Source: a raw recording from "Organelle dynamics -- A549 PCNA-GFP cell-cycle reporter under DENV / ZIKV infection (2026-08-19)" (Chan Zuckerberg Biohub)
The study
A549 human lung adenocarcinoma cells, endogenously tagged with PCNA-GFP, were left uninfected or infected with dengue or Zika virus at MOI 5 (70,000 cells seeded per well) and imaged in 3D on a light-sheet and label-free microscope. 25 fields were filmed per condition; fields of one well may overlap and are not independent replicates.

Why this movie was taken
It is one of the dengue recordings, in a collection made to follow cells and organelle markers during infection beside uninfected controls. It was not chosen for what it shows. Left panel: PCNA-GFP (white), a reporter of DNA replication foci in S phase. Right panel: label-free phase of the same field, one plane. No channel reports which cells are infected. 67 frames, 30 min apart, from 5 h to 38 h after infection; the addition of virus is not filmed. 0.227 µm per pixel. Fluorescence is a projection that may not span the cells' whole depth, shown with gamma 0.55 and fixed contrast; the brightest parts can saturate. Bleaching, drift and focus are not corrected.

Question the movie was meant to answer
Do the PCNA signal, cell-cycle progression and cell appearance change over time in a dengue-exposed culture, and if so, how and when?

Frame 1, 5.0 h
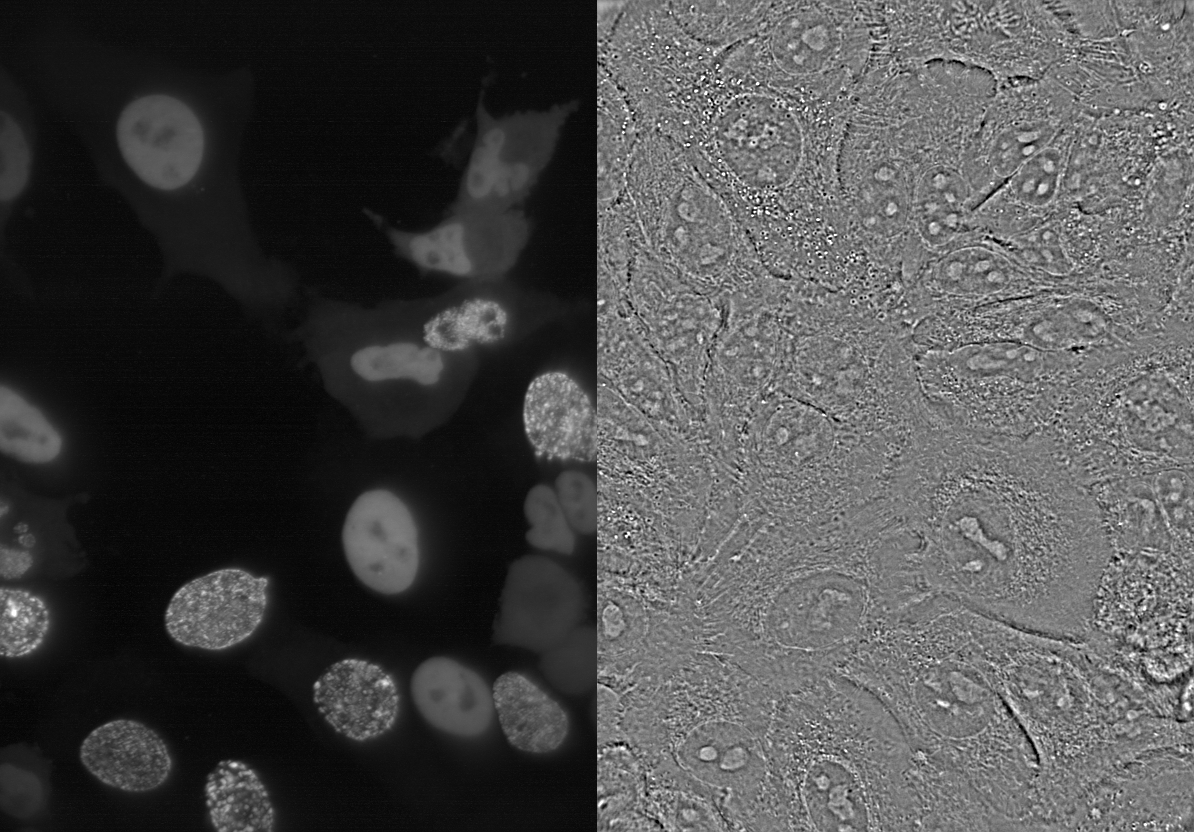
These A549 lung epithelial cells carry GFP on PCNA, the ring-shaped clamp that holds DNA polymerases on their template. Outside S phase, PCNA is spread through the nucleoplasm and largely absent from nucleoli. During S phase it is loaded at replication forks, whose clusters appear as foci; these typically change from many fine foci early to fewer, larger ones late. Dengue is an RNA virus that replicates on ER-derived membranes in the cytoplasm and does not need PCNA, so any change here would be an indirect effect on the host cell cycle, stress or survival.

At 5 h the culture is cycling asynchronously. About eight labelled nuclei are replicating DNA, most with dense fine foci and a few with coarser ones, while neighbours with smooth PCNA and dark nucleoli are in G1 or G2, which this marker alone cannot separate. Many nuclei seen in phase have little or no GFP, so the reporter follows only part of the population. Most cells are spread, with intact nuclei and clear nucleoli. A granular, heaped cluster at one edge, with dim PCNA outside nuclear outlines, may already be rounding or dying. Infection has probably reached only entry and early translation, so none of this can be assigned to virus.

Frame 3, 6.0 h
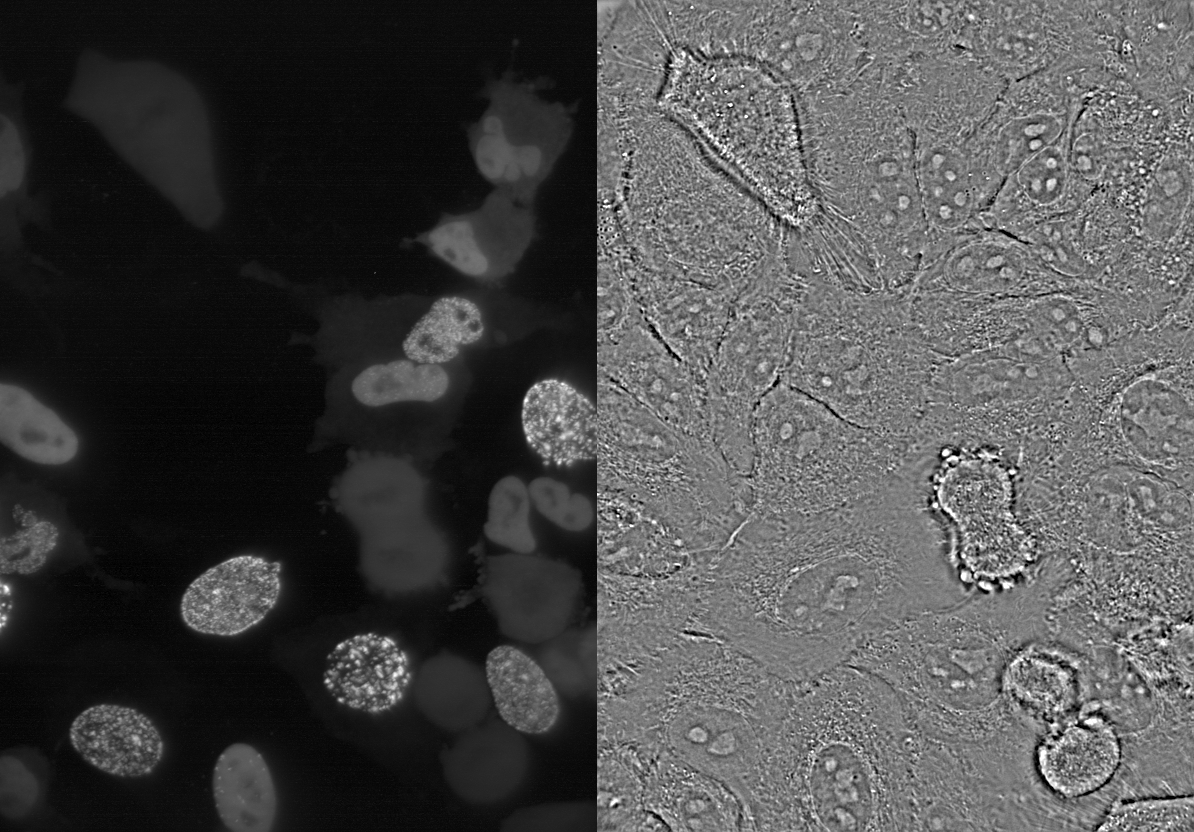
Three labelled cells entered mitosis within this hour, so their smooth PCNA at 5 h marked G2, which the earlier note could not tell from G1. As each nuclear envelope broke down, PCNA was released and diluted through the cell, turning a bright nucleus into a dim, cell-wide haze. Two cells lost nuclear PCNA by 5.5 h: by 6 h one is pinching at its middle with blebs at its poles, and the other has become two round daughters, still without evident PCNA-rich nuclei. The third has just broken down its envelope and is retracting on thin fibres.

Replication also advances. One nucleus lost its coarse foci and became nearly smooth, consistent with finishing S phase, while a round neighbour's foci grew brighter and coarser. An elongated, previously smooth nucleus is faintly speckled, perhaps starting S phase.

The heaped cluster has partly flattened, so some of it may be post-mitotic cells respreading rather than dying. Nothing here suggests a cell-cycle block, though which cells are infected is unknown.

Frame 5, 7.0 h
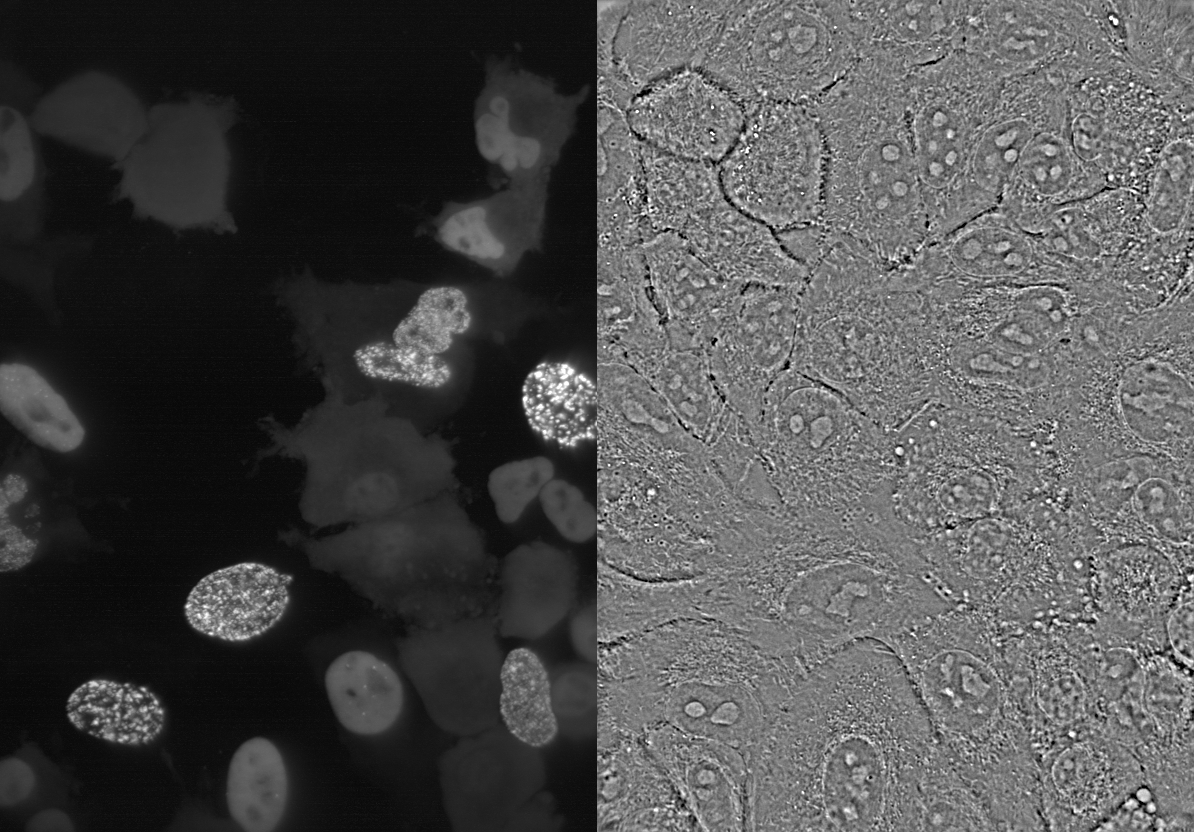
The dengue-exposed culture keeps cycling, and neighbouring cells now cross both borders of S phase. The round nucleus with coarse foci finishes replicating: it keeps only scattered foci over a smooth background at 6.5 h and a few points at 7 h, as forks terminate, PCNA is unloaded and the cell enters G2. In the opposite direction, the faintly speckled elongated nucleus fills with bright foci by 6.5 h, confirming S-phase entry as PCNA is loaded onto newly fired origins. Another nucleus near the lower edge has coarser foci, suggesting progression through S phase.

All three mitoses produced two daughters. The retracting cell had become two round cells by 6.5 h, and both are flattening by 7 h. One daughter of the pinching cell shows a faint PCNA-containing nucleus, so its rebuilt envelope is probably importing PCNA again. Its neighbours still show mostly cell-wide haze although phase resolves nuclei in several, so PCNA recovery lags behind respreading. No arrest or death is evident.

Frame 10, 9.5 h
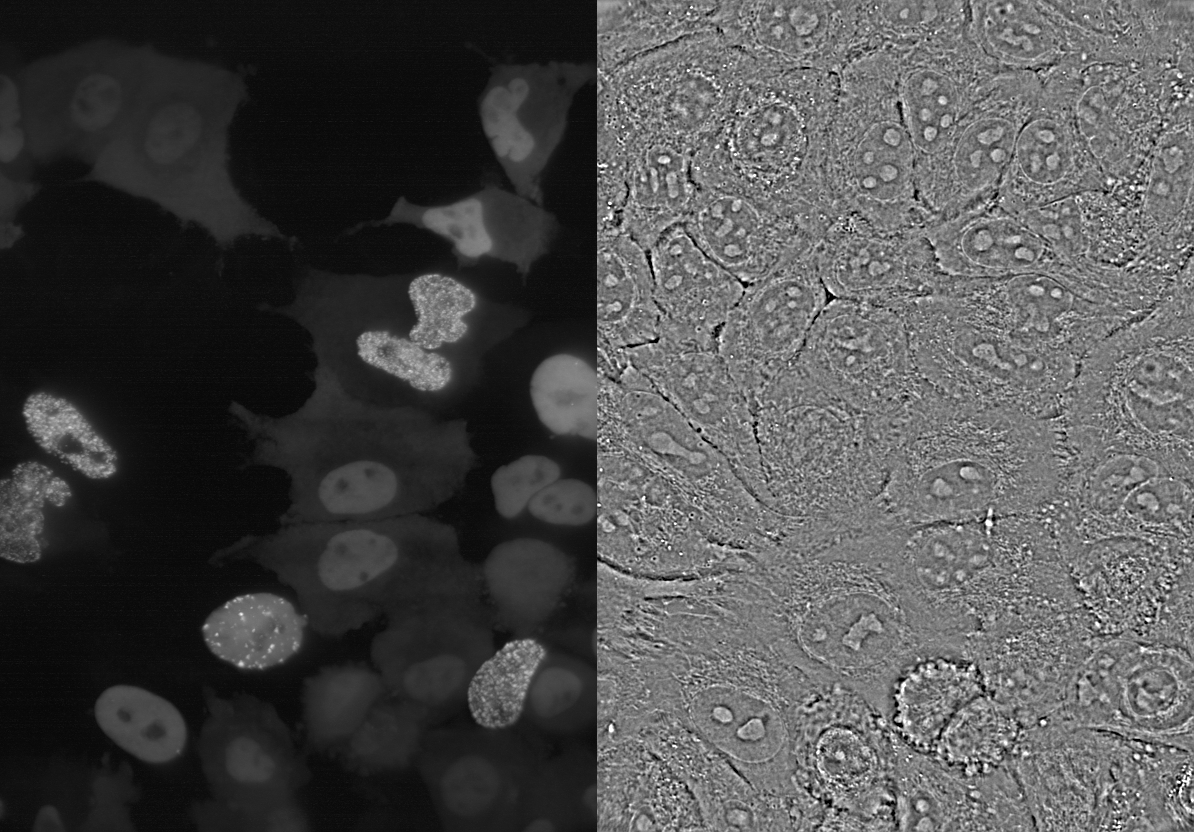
S phase, G2 and mitosis all keep running in this dengue-exposed culture. Three nuclei finish replication: the one near the lower edge, the one at the right border and the central oval one. In the oval nucleus, fine foci merge into fewer, coarser ones by 9 h against dark nucleoplasm, then only scattered points remain on a bright, even background by 9.5 h. Most clamps were therefore held at late-replicating clusters and released within about 30 min as forks terminated. An elongated, smooth nucleus at the left enters S phase at 7.5 h and stays filled with foci.

The round nucleus that ended replication around 7–7.5 h loses its envelope between 8.5 and 9 h and is two blebbing daughters by 9.5 h, so its G2 lasted under about 2 h. Another smooth nucleus below it entered mitosis by 8 h and divided.

The earlier daughters rebuild nuclear PCNA over 2–3 h, probably by import, with dark nucleoli reappearing; cytoplasmic PCNA persists. No viral arrest is apparent.

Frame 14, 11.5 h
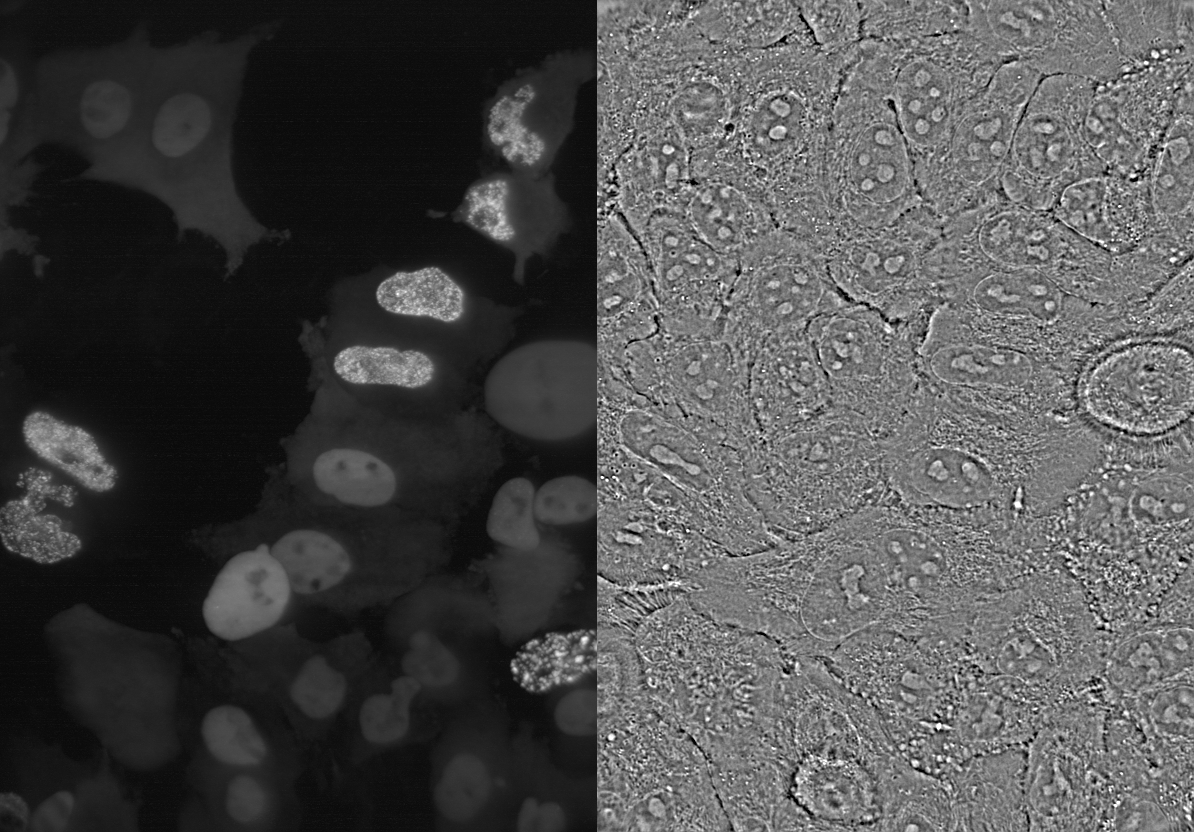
The dengue-exposed culture is still driving cells across every cell-cycle boundary at 11.5 h, with no sign of a block. The two lobed, smooth nuclei near the upper right border were in G1: the upper one loads PCNA into foci by 10 h and the lower by 10.5–11 h, as origins fire. The nucleus near the lower right border coarsens from fine foci to large clusters, as expected when S phase moves toward late-replicating chromatin. The central oval nucleus loses its last foci over about an hour and settles into G2.

Two other smooth nuclei, one at the right border and one at the lower left, break down between 11 and 11.5 h, spilling PCNA through the cell. The first cell is already round; the second is still spread. A cell without evident GFP aligns chromosomes at 10 h, cleaves by 10.5 h and respreads as two daughters, so division is not confined to reporter-positive cells. The blebbing daughters seen at 9.5 h also flatten and regain weak nuclear PCNA.

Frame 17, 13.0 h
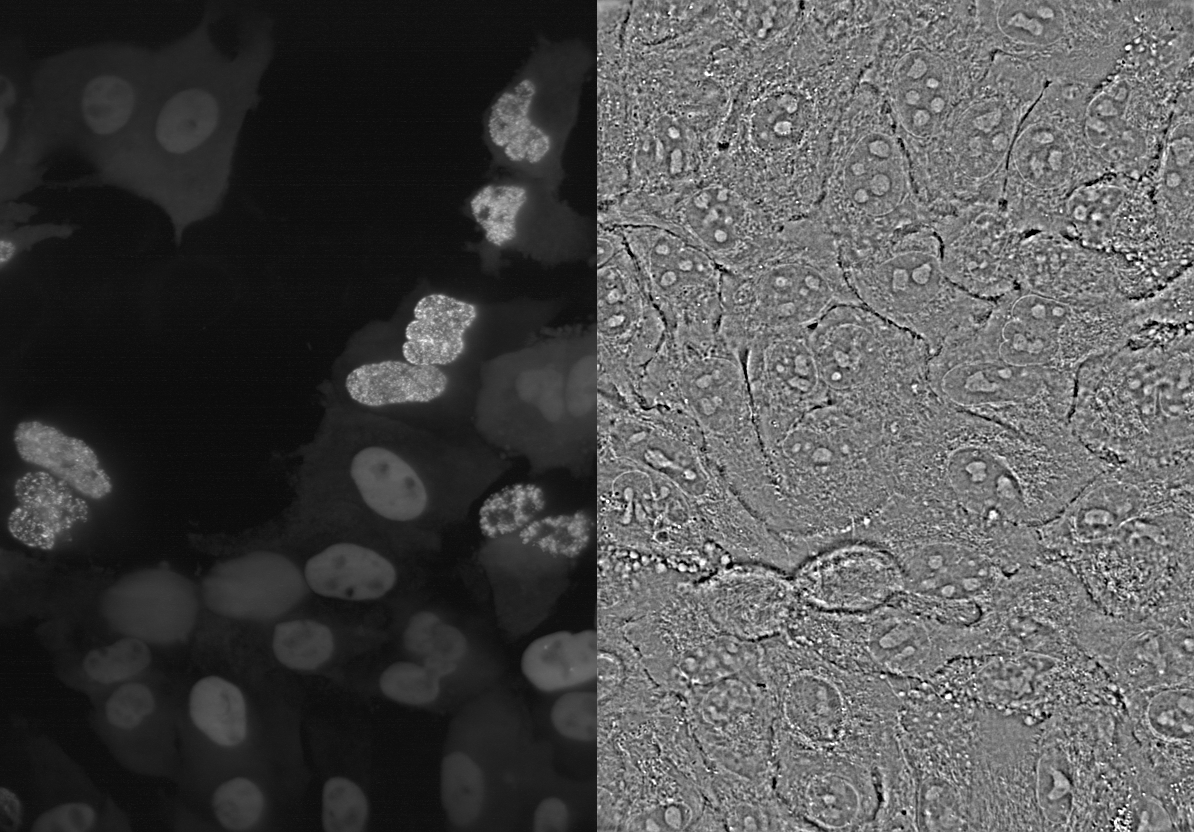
At 13 h the dengue-exposed culture still starts, finishes and divides without visible delay. Two adjacent nuclei near the right border switch together from smooth PCNA at 11.5 h to clustered foci by 12 h, so both entered S phase within 30 min. Such synchrony suggests sister cells or a binucleate cell sharing cyclin-CDK activity. Just below, the late-S nucleus keeps coarse foci at 12 h, retains a few points at 12.5 h and is smooth by 13 h, as its last forks unload PCNA and it enters G2.

Both cells seen breaking down at 11.5 h have divided, and their daughters already show faint nuclear PCNA by 13 h. Import therefore begins within about an hour of division, although full recovery takes longer. The central oval nucleus, which lost its last foci by about 11 h, releases PCNA by 12.5 h and becomes two round daughters by 13 h. Its G2 therefore lasted only about 1-2 h, like that of its round neighbour, and close to the 129 min reported for HeLa cells [PMC3447815]. The dimmer smooth oval nuclei just above it are the two daughters of the cell that pinched at 6 h, now in G1.

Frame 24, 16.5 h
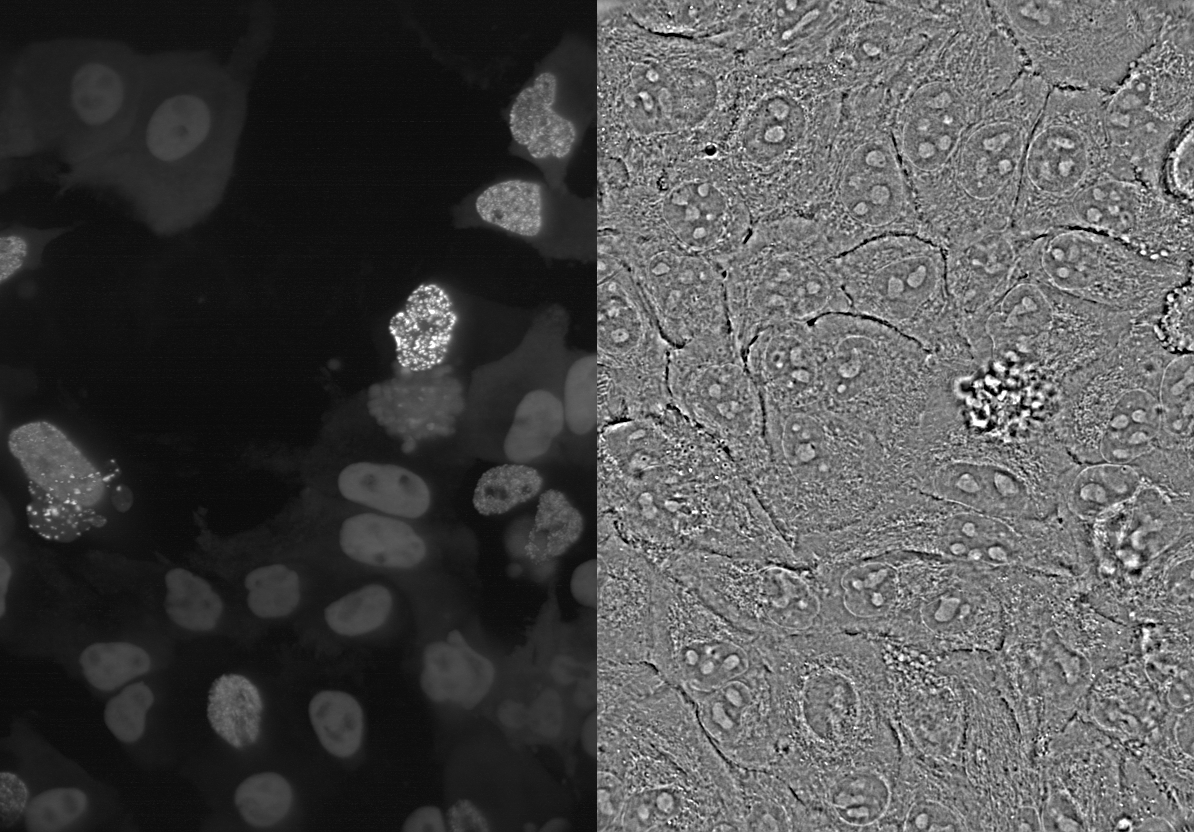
Cell death now joins proliferation. A dim cell beside the replicating pair at the right border contracts into a cluster of blebs by 14 h, then shrinks. Near the centre, the elongated S-phase nucleus loses its foci by about 15–15.5 h, then breaks into PCNA-containing lumps by 16 h as its cell becomes a grape-like cluster. This resembles apoptosis, in which caspases dismantle the nucleus and actomyosin drives blebbing. Its focus loss, about 9 h after S phase began, could mean completed replication or early dying.

Blebs do not always mean death: lower on the right border, the nucleus that finished S phase at 13 h releases PCNA into a round cell by 14.5 h. The cell becomes two blebbing halves at 15 h, and nuclei reform by 16.5 h, so it divided after a G2 of about 1.5 h. At left, a lobed replicating nucleus gathers its clamps into fewer, brighter points, some in small separate compartments, as in late S phase in a nucleus with micronuclei.

A smooth nucleus near the bottom enters S phase from 14 h, and the daughters seen at 13 h regain nuclear PCNA by 15 h. The upper daughter of the 6 h central division remains smooth, in G1. Dengue can kill A549 cells in other work [PMC3817122], but these deaths could also reflect imaging stress or replication damage.

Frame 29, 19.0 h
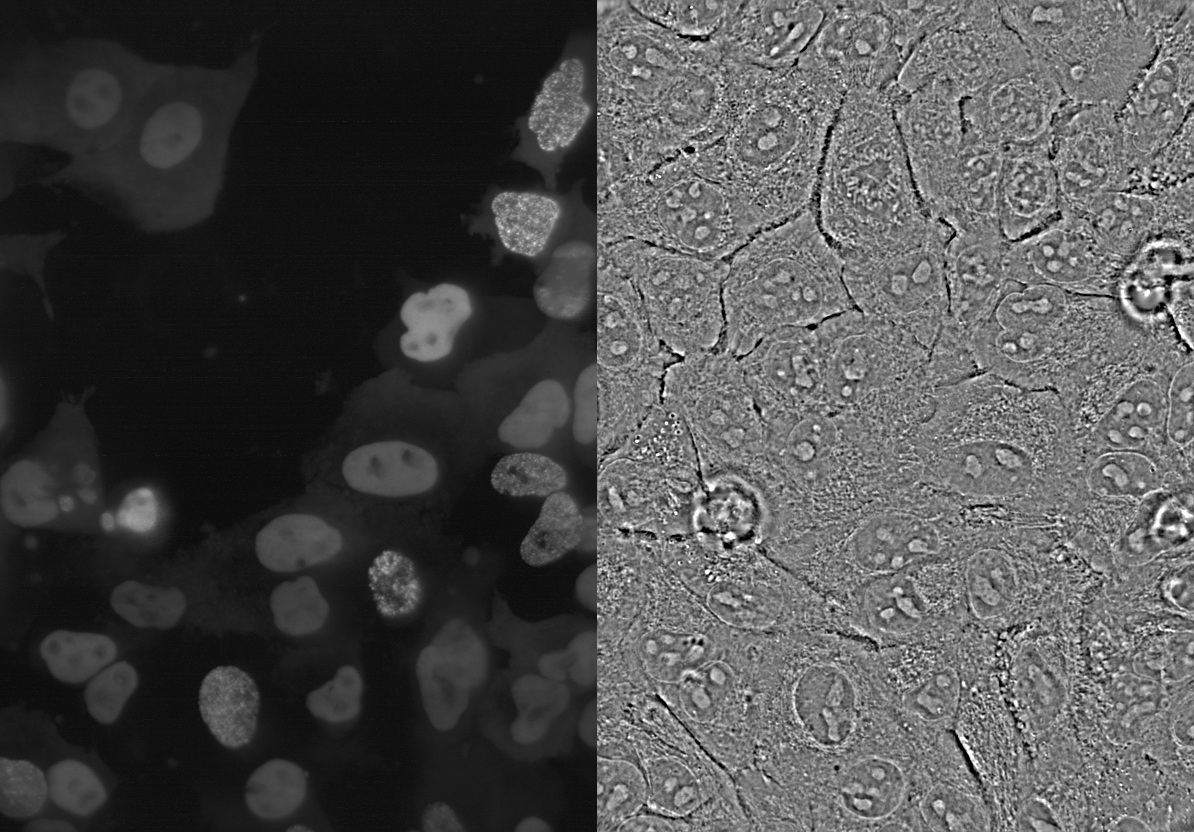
The dengue-exposed culture still replicates and divides while some cells die. The central nucleus with bright foci passes through late S phase: its clamps gather into larger, mostly peripheral clusters by 17.5 h, then nearly all unload by 18 h, leaving smooth PCNA and dark nucleoli. A smooth nucleus nearer the bottom enters S phase at 18.5 h and has bright foci by 19 h. Two cells without evident GFP align chromosomes at 17.5 h, divide by 18 and 18.5 h, and respread.

At left, the upper nucleus turns smooth by 17 h, then condenses from 17.5 h as its cell blebs and rounds, consistent with apoptosis soon after replication. Its lower, lobed neighbour with micronuclei unloads its last points by about 17.5 h too, but stays intact in a cell still spread at 19 h. Reaching the same cell-cycle stage therefore does not decide which cell dies.

The upper daughter of the 6 h central division remains smooth and intact about 13 h after it was born, still in G1.

